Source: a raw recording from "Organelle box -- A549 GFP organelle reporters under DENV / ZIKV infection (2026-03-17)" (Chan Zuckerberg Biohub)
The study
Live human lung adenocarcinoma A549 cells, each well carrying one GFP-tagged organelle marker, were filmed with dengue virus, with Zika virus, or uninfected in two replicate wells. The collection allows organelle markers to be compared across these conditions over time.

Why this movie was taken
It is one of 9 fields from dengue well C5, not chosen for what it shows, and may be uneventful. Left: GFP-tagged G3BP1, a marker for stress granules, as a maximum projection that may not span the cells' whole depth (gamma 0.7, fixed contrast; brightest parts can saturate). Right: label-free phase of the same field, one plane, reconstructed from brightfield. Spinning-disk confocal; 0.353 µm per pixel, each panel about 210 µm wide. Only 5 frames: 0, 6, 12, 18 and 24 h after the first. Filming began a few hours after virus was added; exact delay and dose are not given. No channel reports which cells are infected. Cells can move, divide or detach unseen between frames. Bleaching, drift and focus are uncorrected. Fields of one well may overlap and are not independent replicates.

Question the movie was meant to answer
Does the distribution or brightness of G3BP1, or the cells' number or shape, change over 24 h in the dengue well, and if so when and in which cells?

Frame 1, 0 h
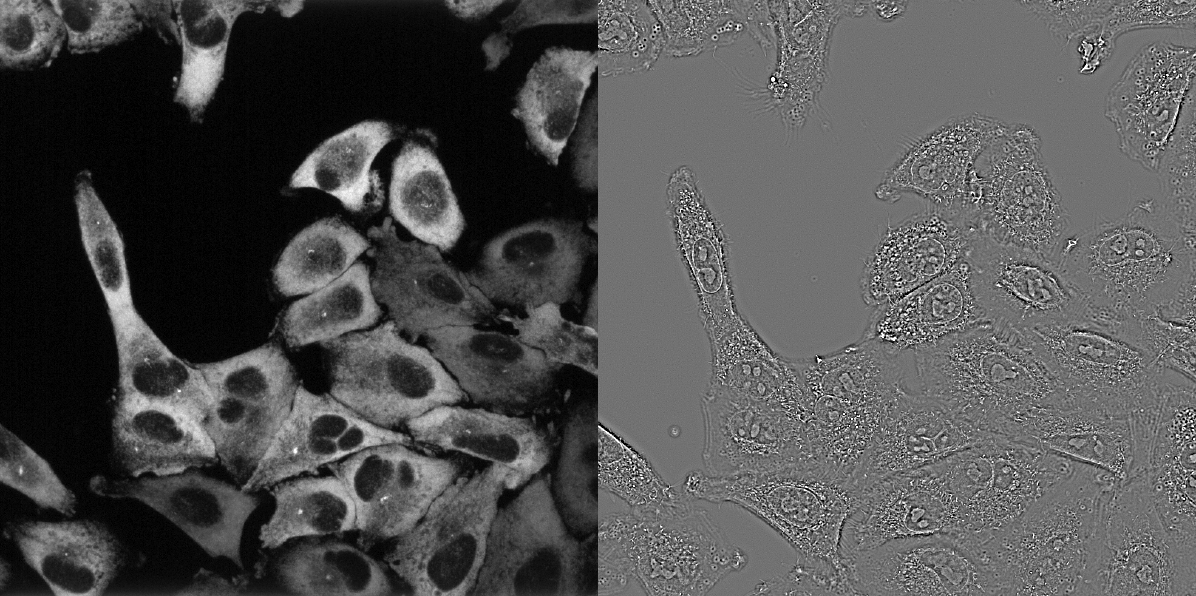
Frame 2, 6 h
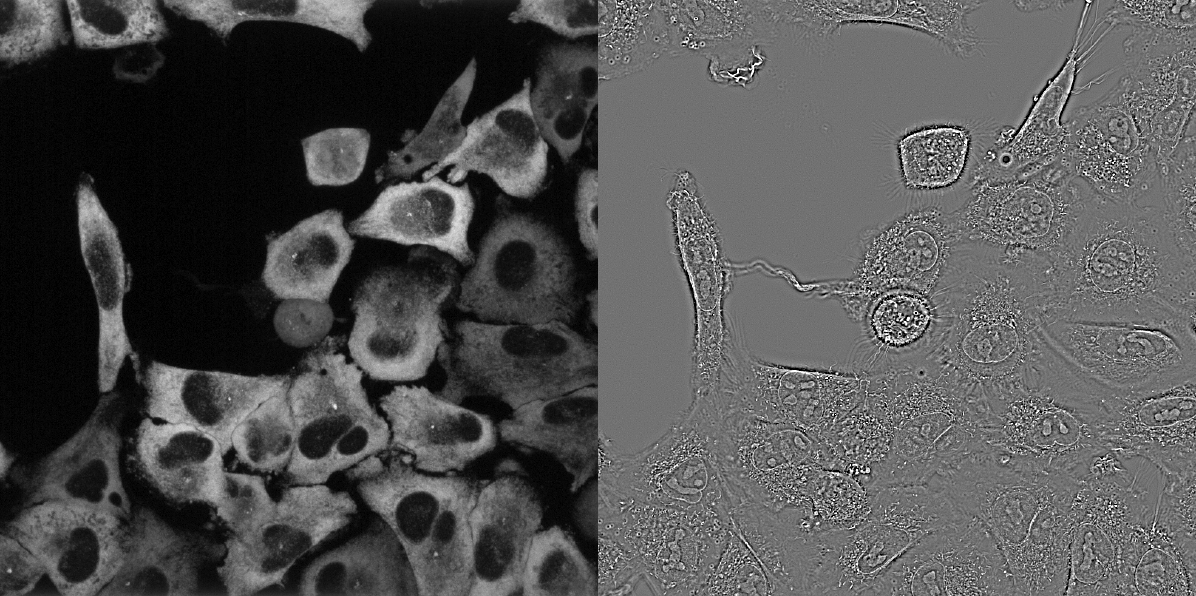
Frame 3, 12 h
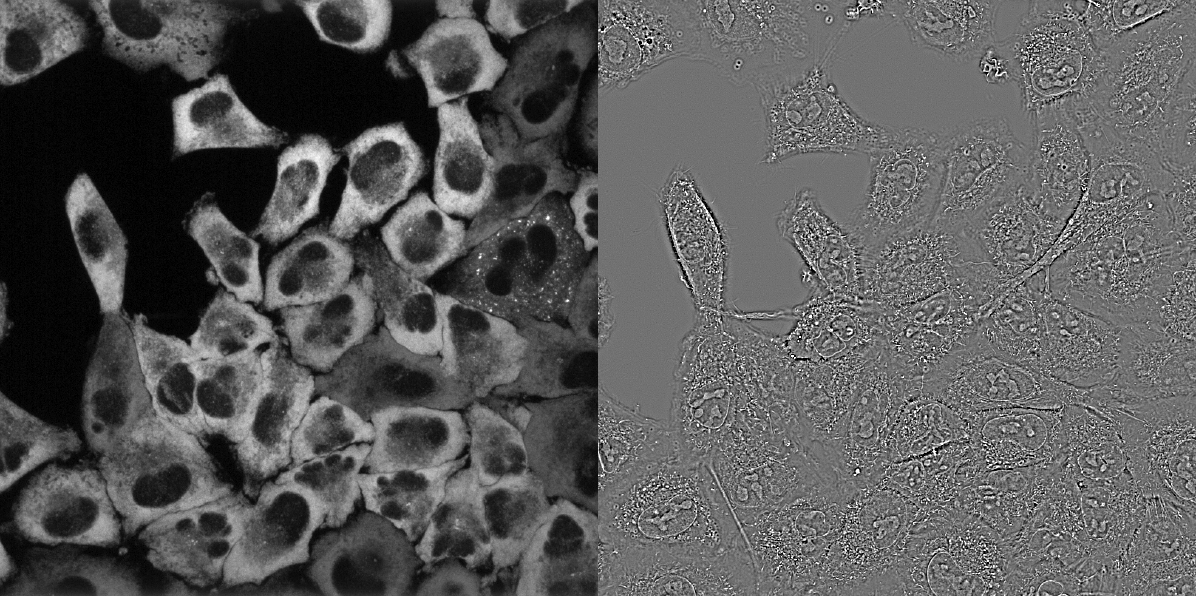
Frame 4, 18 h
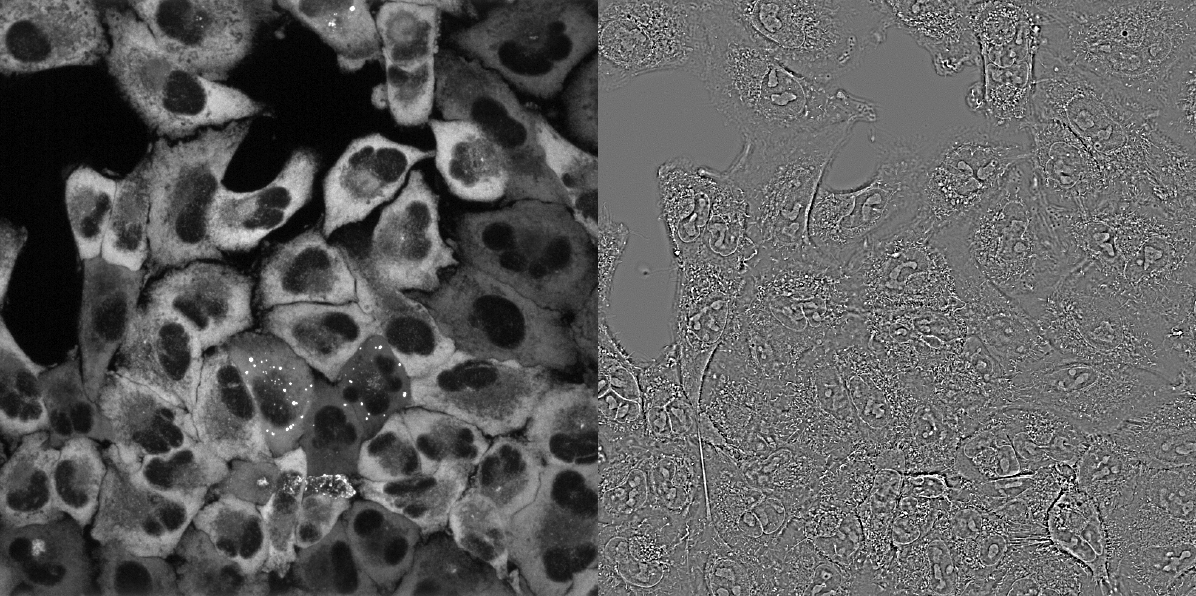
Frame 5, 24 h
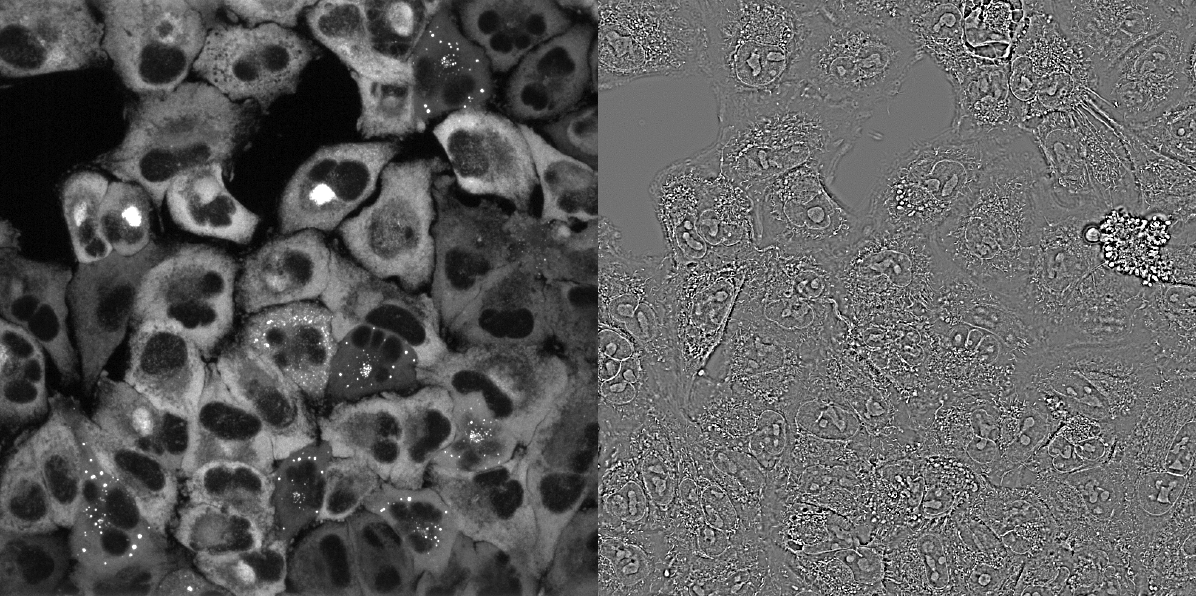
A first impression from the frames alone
A G3BP1-poor juxtanuclear zone turns into a single large G3BP1 mass. Seen: the zone beside the nucleus is dimmer than the surrounding cytosol at 12 h. It gains a faint, smooth centre at 18 h in cells that probably match mass-bearing cells at 24 h, where the mass is compact and in some cells saturated. Known: stress granules usually appear as many scattered foci, and other work links flaviviral RNA sites with G3BP1. Inference: a compartment that first excludes cytosol later recruits or traps G3BP1, perhaps remodelled ER with viral RNA, or an aggresome of tagged protein. The smooth intermediate argues against simple merging of scattered granules, but six unseen hours prevent proof.

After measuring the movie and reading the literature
G3BP1 gathers beside the nucleus in dengue-exposed cells
In one dengue-exposed field about six cells held a compact lump of the stress-granule protein G3BP1 beside the nucleus at the last time point, while two uninfected fields showed none; whether the virus causes it, and how it forms, is untested.

First, what is missing: no channel marks virus, ER or RNA, there is one dengue well, and no matched-density control was available. Cause and mechanism are therefore untested.

What is seen: in the main dengue field, 4 of 4 traced cells that had no mass at 18 h held one beside the nucleus at 24 h, in an area dimmer than cytosol before. About six such cells are present away from the edges. Contrast is 1.4 to 2.1 in two and at least 3.4 in two that saturate. The two brightest masses cover 30-38 um2. The smooth faint centre at 18 h is clear in 1 of 4, faint in 1 and absent in 2, so the proposed sequence of dim zone, smooth centre and mass rests on one cell. Sampled cytosol fell in 4 of 4 cells while the field as a whole did not dim, which fits redistribution.

Measurements that went against the reading: the dim zone is as common in uninfected cells, so it is a place and not an early stage of infection. The crescent cell's sampled zone became relatively dimmer between 12 and 18 h. A point meant as halo in the clearest cell was brighter than the centre at 18 h. Detector scores overlap with cytosol wedges in controls, so recognition was by eye and not blind.

Neither of two uninfected fields, one per well, contains a mass. Two of two sister dengue fields accumulate G3BP1 at the same site, but mainly as clusters of puncta. The Zika field has faint centres and punctate clusters, no compact mass.

Display and projection: saturation hides texture in the brightest masses, and a maximum projection can flatten a shell or a stack of granules into a solid disc, so compactness is uncertain there. It is unlikely to create the accumulation, since the crescent cell's mass is unsaturated and controls were processed alike. Five frames hide any granule stage.

Most likely (about 40%) G3BP1 joins the clustered ER that flaviviruses build beside the nucleus; G3BP1 is already known with Zika dsRNA and replication complexes in fixed cells and with dengue RNA in puncta. Fusion of granules (25%) and an aggresome (20%) remain serious rivals. What is left as new is the appearance of one compact G3BP1 body in living dengue-exposed cells within six hours, a new case of a known kind. Minutes-scale imaging with an ER marker, then dsRNA, NS3, ubiquitin and vimentin staining in replicate wells, would decide.

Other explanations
1) Coalescence or central clustering of stress granules, RNase L bodies or viral-RNA/G3BP1 granules: about 25%. For: DENV_1, DENV_6 and Zika cells have clusters of puncta at the same site, and DENV_6 masses look like fused puncta; A549 cells make RNase L bodies (PMC10830107). Against: 4 of 4 traced cells show no dispersed granules at 18 h, though the 6 h gap is ample for granules to form and fuse. 2) Aggresome or other centrosome-centred deposit of GFP-G3BP1, or collapse in sick cells: about 20%. For: single, juxtanuclear, compact; cytosol dimmer afterwards in 4 of 4. Against: smooth low-contrast centre in B, shell-like form in DENV_1; no mass in bright uninfected cells. 3) Well effect, culture age or density without virus: about 10%. Against: neither uninfected well shows it at 24 h, but those fields are less covered (0.68-0.69 against 0.77-0.79), so matched density was not tested. 4) Thickness, projection or mismatched cells: about 5%. Against: A is unsaturated and still above its cytosol; phase shows spread cells.

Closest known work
Nearest: PMC6613768 (opened): G3BP1 colocalises with dsRNA, NS5 and E in ZIKV-infected Huh7 at one day; fixed, ZIKV. PMC10754076 (opened): flavivirus ER clusters merge into one perinuclear main replication compartment, filmed for ZIKV and reported for DENV; an ER marker, and no G3BP hit in the text search. PMC4081823 (opened): G3BP1 colocalises with DENV-2 RNAs at 24 h in Huh7, in cytoplasmic puncta; no single mass in passages read. PMC8857493 (opened): with VCP inhibited in flavivirus infection, G3BP puncta overlap dsRNA and lie beside NS3 convoluted membranes. PMC10830107 (opened): A549 cells, G3BP1-dependent condensation of flavivirus RNAs; RNase L bodies. PMC11578589 (opened): ZIKV gathers IGF2BP1/2/3 and YBX1 in the perinuclear replication compartment. PMC9640912 (opened): live DENV, perinuclear ER signal rises over 20 h; no G3BP1 seen in passages. PMC12282152 (opened): arterivirus draws G3BP1 into the perinuclear dsRNA region, as foci. Left as new: in living dengue-exposed A549, a compact single G3BP1 body appearing in a formerly dim zone within 6 h (4 of 4 traced cells), with a smooth intermediate in one. Passages, not whole papers, were read.

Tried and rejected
Opening/local-percentile detectors were useless: cytosol wedges beside dim neighbours scored as high as masses. The ray detector scored the six main-field masses I list high, but wedges reached 1.90 in uninfected fields, so it ranks candidates and does not classify; it also missed the DENV_1 shell-like body at its 1.3 cutoff. Thumbnails were not scored blind, and those for dengue and Zika sister fields at 0-12 h were not inspected (whole frames 1 and 3 were). The dim zone as a dengue-specific early sign was tested and rejected. A smooth 18 h centre before every mass was rejected (1 clear, 1 faint, 2 absent). One large mass as the usual dengue form was rejected (1 of 3 fields).

